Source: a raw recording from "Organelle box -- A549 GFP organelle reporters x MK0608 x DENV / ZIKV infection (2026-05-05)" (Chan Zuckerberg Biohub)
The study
Live human A549 lung adenocarcinoma cells, each well with one GFP organelle marker and one mCherry virus reporter, are imaged with or without dengue or Zika virus, in the antiviral MK-0608 (blocks viral genome replication) or its solvent DMSO.

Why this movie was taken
It is one of 16 fields of the uninfected, DMSO-treated well, the control for the MK-0608 well (G3) and the Zika-infected well (G4). Top left: GFP-G3BP1, a stress granule marker. Top right: label-free phase, one plane. Bottom left: mCherry reporter pAL17, a Zika translocation sensor; from general knowledge, such sensors are anchored in the endoplasmic reticulum and enter the nucleus when cut by the viral protease. Bottom right: merge, GFP green, mCherry magenta. Spinning-disk confocal; 4 frames, at 0, 6, 12 and 18 h after the first; 0.353 µm per pixel. GFP is a maximum projection that may not span the whole cell depth. Display uses gamma 0.7 and fixed contrast; bright parts can saturate. Bleaching, drift and focus are uncorrected, and cells can move, divide or detach unseen between frames.

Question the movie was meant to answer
Without virus or antiviral, how are G3BP1 and the Zika reporter distributed, and do they or the cells change over 18 h?

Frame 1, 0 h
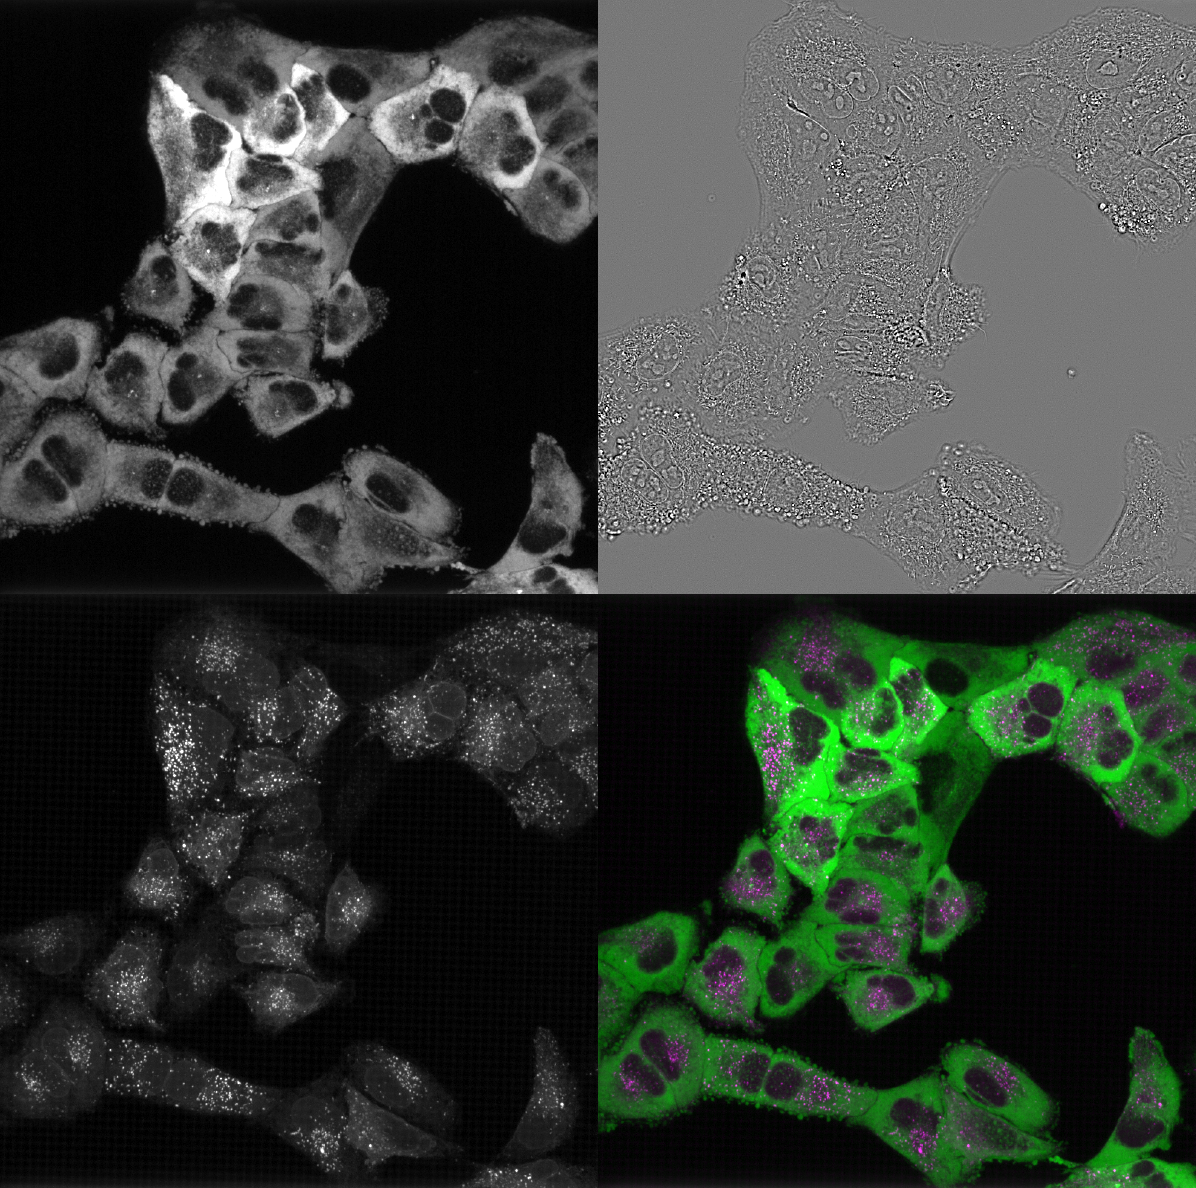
These A549 cells are flat lung epithelial cells growing as connected islands with bare substrate between them. Their G3BP1 is an RNA-binding protein that normally stays dispersed in the cytoplasm. When stress stalls translation, G3BP1 and the released mRNAs condense into stress granules. The second reporter should stay tethered to the ER until a Zika protease cuts it and frees its mCherry part to enter the nucleus. With no virus or MK-0608 here, the well tests whether either sensor, or the cells themselves, change through culture, DMSO and imaging alone.

At the start, translation stress looks low: G3BP1 fills the cytoplasm smoothly and is excluded from the nuclei, and no cell shows a field of large granules. A few cells hold one or several small G3BP1 dots, too sparse to call a stress response. The many dots over one cell in the lower strand are surface blebs seen from above, because phase shows blebs at the same place. G3BP1 level differs severalfold between neighbours, probably reflecting unequal expression.

The Zika reporter forms a cytoplasmic haze, many bright puncta, often beside the nucleus, and thin rims with faint discs at many nuclei. Rims fit the ER-continuous nuclear envelope, and the discs are no sign of cleavage on their own, since they are only about as bright as the haze. The puncta may be lysosomes, where mCherry is known to keep its fluorescence (PMC3931630), or reporter aggregates. Many nuclei are already paired or lobed, and small blebs cover much of the lower strand and several other cells, so the culture is not uniform even without infection.

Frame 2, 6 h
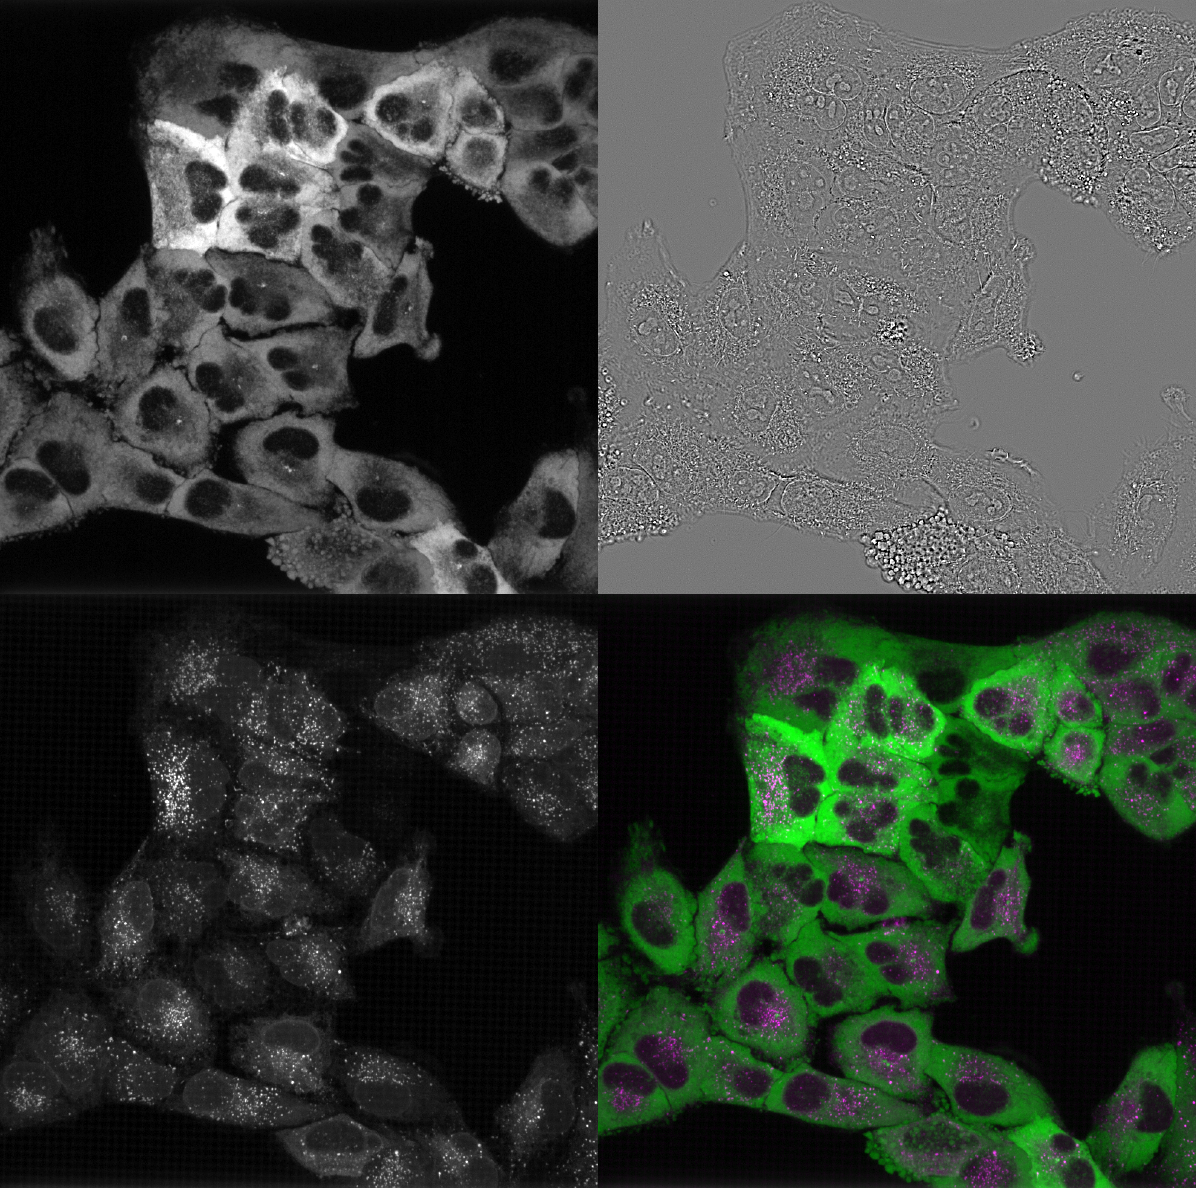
The epithelial cells keep migrating and spreading: cells of the central island have moved into the space that separated them from the lower strand, and the two now meet at new contacts. Cells cover about 62% of the field, up from 53%. Proliferation probably continues too. At the upper bay edge, two small, compact cells lie side by side where a larger cell sat, consistent with daughters of an unseen division, although migration could also have paired them.

Translation stress still looks low, because G3BP1 stays smooth and cytoplasmic, with only sparse dots. Lobed or multiple nuclei remain about as common as at the start, from faulty mitosis, deformation or both. Blebs have subsided along much of the lower strand, but one cell beneath it bears a large cluster of G3BP1-containing blebs. It is probably the blebbed cell with unusually strong reporter haze seen in that strand at 0 h, so it has either kept blebbing or blebbed again. It stays attached, so this need not be death.

The Zika reporter remains in puncta and perinuclear haze, giving no clear sign of cleavage. The blebbing cell shows the tethered state best, with a bright rim around a dark nucleus. The brighter haze over the compact pair probably reflects thicker cytoplasm around the nuclei.

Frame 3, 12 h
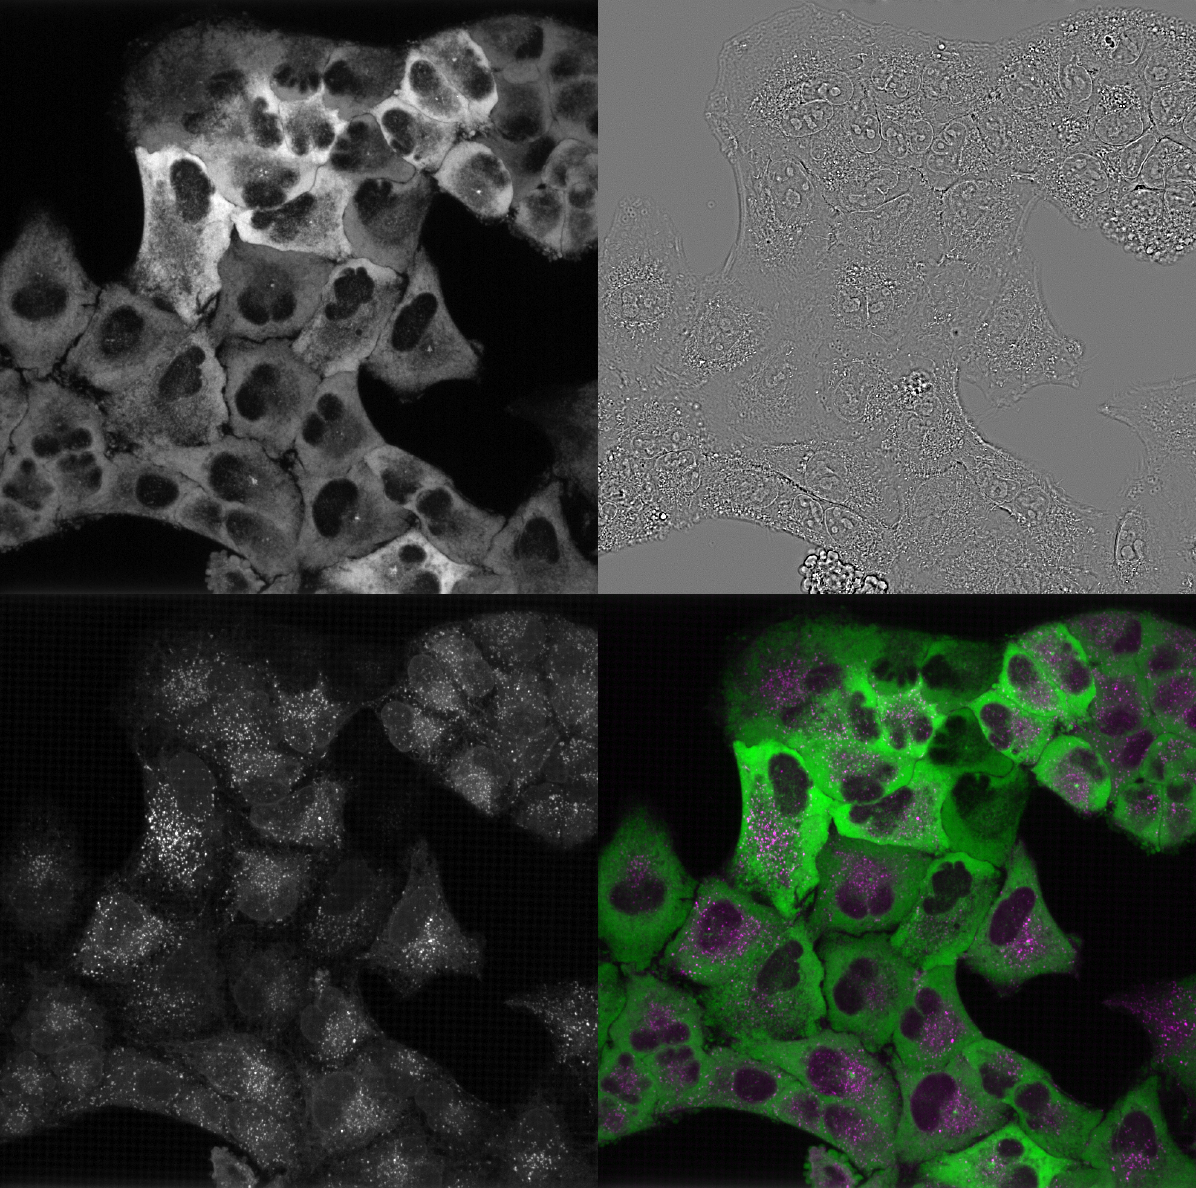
The epithelial cells keep migrating and spreading, merging the central island and lower strand into a more continuous sheet that covers about 69% of the field. Most of the slits between them have closed. The narrow cell with curled corners at the bay edge has flattened into a broad triangle. Another cell, with little G3BP1 but many reporter puncta, has advanced across the bare substrate from the field edge, where only its margin showed at 6 h. The bright G3BP1 group at the upper bay now counts four cells where three stood, so another unseen division or an arrival is possible. Blebbing persists locally: a small, heavily blebbed cell lies below the strand and has the same strong reporter haze as the earlier blebbing cell, so it is probably that cell contracted. A tight group at the upper bay is also blebbed.

The brightest G3BP1 cell, at the left edge of the central island, has elongated, and its lobed nucleus now looks oval. So some lobing is probably reversible deformation.

G3BP1 remains diffuse, with no broad translation stress. Its single dots often sit beside the nucleus, unlike scattered stress granules, and may be aggregates near the centrosome.

The reporter stays in puncta and haze, but its brightest puncta are fading while the haze holds steady. Bleaching, focus or turnover of the puncta could explain this. Faint nuclear discs and rims look much as at the start, and none shows strong accumulation indicating cleavage.

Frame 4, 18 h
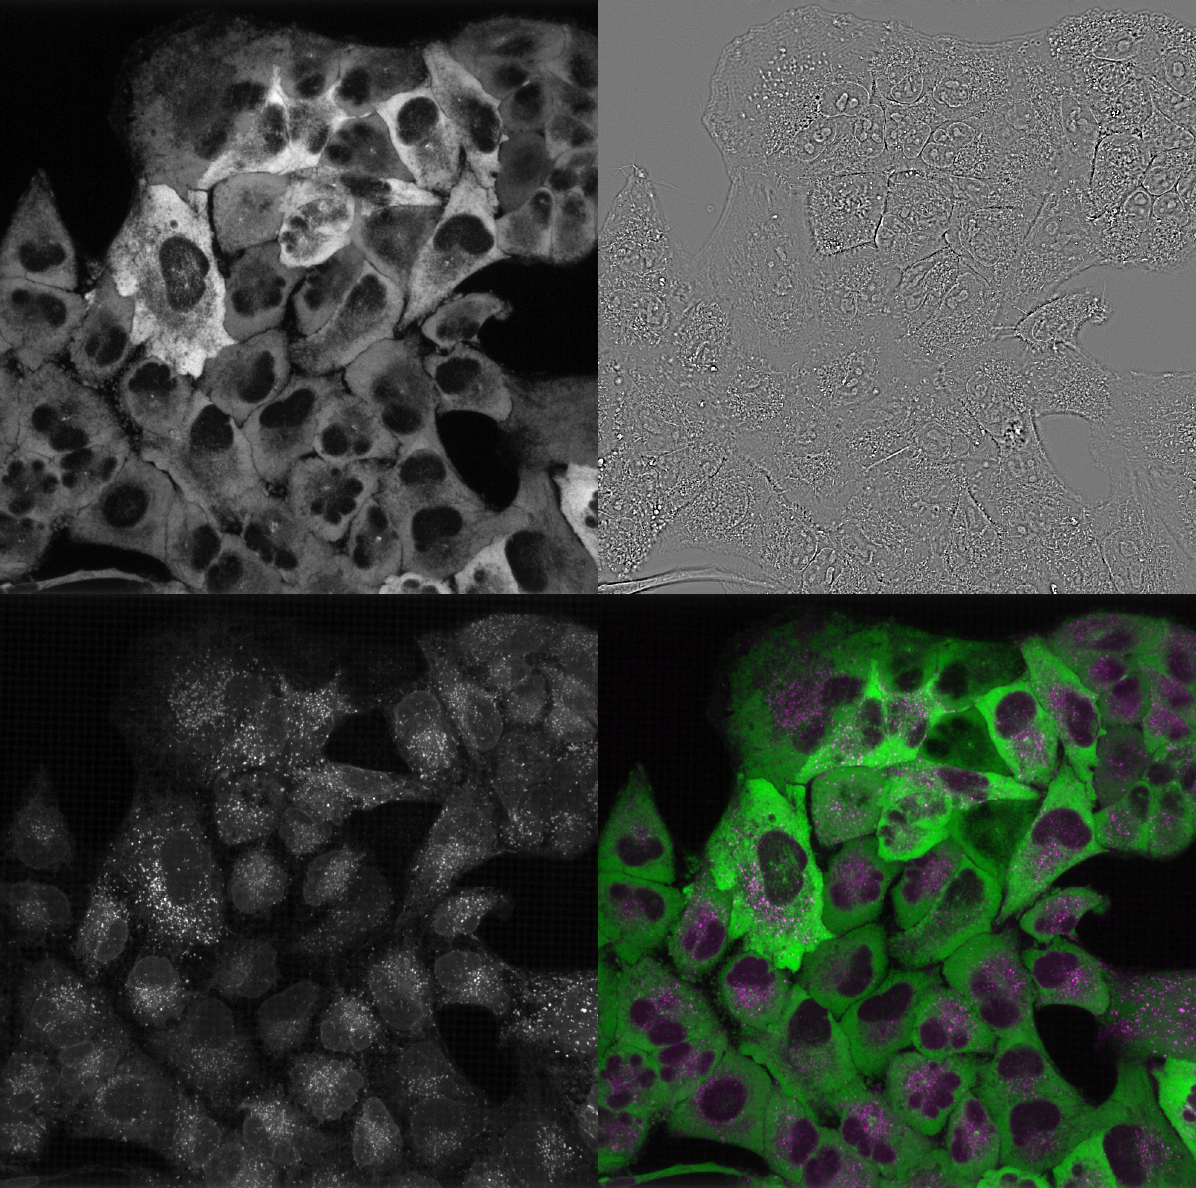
The epithelial cells keep closing the sheet, which now covers about 78% of the field, through migration and proliferation. A squarish cell in the upper island is probably in mitosis: its G3BP1 spreads through the whole cell with no nuclear hole, phase shows no nuclear outline, and two small central clumps exclude both G3BP1 and the reporter, as condensed chromosomes would. Two smaller cells occupy the place of the broad triangular one, and another pair replaces a large cell at the left edge, consistent with unseen divisions. The cell that crossed bare substrate has met the island, closing off the lower bay as a gap about 30 µm across, while the upper bay stays open. A rounded cell with bright G3BP1 there has apparently stretched down into a pointed shape. Blebs have largely subsided on the upper bay group, arguing against death there; the blebbed cell below the strand is no longer visible, its fate unknown.

Nuclear abnormality persists: one cell has a rosette of lobes, and a compact, bright cell has a nucleus in several lobes or fragments amid patchy G3BP1. Faulty mitosis therefore remains possible for some cells. Those patches may be cytoplasm between the lobes, or an overlapping neighbour, rather than granules.

Elsewhere G3BP1 stays diffuse with sparse dots. The brightest reporter puncta are about a third dimmer than at 0 h while the haze is unchanged. Nuclear rims and faint discs have not clearly strengthened since 0 h, and none shows the strong nuclear filling expected of cleavage. This is the baseline to subtract from the Zika well.

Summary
These uninfected A549 cells form an epithelial sheet that kept migrating and proliferating, covering about 53% of the field at 0 h and 78% at 18 h. At 0 h, islands were separated by bare substrate. By 6 h the central island met the lower strand, by 12 h most slits between them had closed, and by 18 h a newcomer had closed off the lower bay as a small gap, leaving the upper bay open. Pairs of smaller cells replaced larger ones at 6 and 18 h, consistent with divisions, and one cell at 18 h is probably in mitosis, with G3BP1 throughout and clumps like condensed chromosomes.

G3BP1, which joins stalled mRNAs in stress granules, stayed dispersed in the cytoplasm, apart from sparse dots and one patchy, bright cell at 18 h with a lobed or fragmented nucleus. Broad translation stress was therefore not evident. The Zika reporter, expected to remain ER-tethered without viral protease, stayed in puncta and perinuclear haze. Nuclear rims and faint discs were present from the start and did not clearly strengthen. Blebs came and went locally, and lobed or multiple nuclei were about equally common throughout.

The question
The movie answers this largely. The distributions are clear in all four frames: G3BP1 is diffuse, cytoplasmic and largely excluded from nuclei, while the reporter is punctate and perinuclear. Neither redistributed across the population. In one Zika-infected field of the same experiment, the reporter came to fill most nuclei by 12 to 18 h and G3BP1 foci multiplied, so both sensors can respond and their quiet here is meaningful. One modest change did occur: the brightest reporter puncta lost about a third of their brightness while the haze held steady. The same fading in another DMSO field and an MK-0608 field suggests culture or imaging, not the antiviral. The cells did change: they spread, merged and became more crowded.

Six-hour gaps could hide transient granules, and prevent secure tracking of divisions or the blebbed cell's fate. One control field cannot separate effects of DMSO, imaging and ordinary culture, and slight reporter leakage into nuclei cannot be excluded.

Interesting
1. Many nuclei are lobed, including a rosette at 18 h, often with reporter puncta clustered between the lobes. A centrosomal hub may indent the nucleus, or mitosis may have failed. The two can be linked: in other human cells, exit from mitosis without division softens nuclei, which microtubules then deform (PMC13672370). The lobing is clear, the cause uncertain. Image DNA, lamin and tubulin every few minutes, and compare the parental cells.

2. Expression is mosaic. Some cells beside the bright upper group have dim G3BP1 and almost no visible reporter, while the newcomer at 12 h has little G3BP1 but many puncta. Uneven transgene expression or silencing is likely; cells lacking reporter could hide infection. Stain for viral protein and total G3BP1, and score reporter-positive cells separately.

3. Blebbing is local and probably often reversible: the lower strand was blebbed at 0 h and smoother at 6 h, the upper group blebbed at 12 h and smoother at 18 h. One cell with strong reporter haze seems blebbed from 0 to 12 h. Changing cortical contractility or adhesion could explain this, but cell identity is uncertain. Fast imaging with myosin inhibition and a caspase dye would separate it from death.

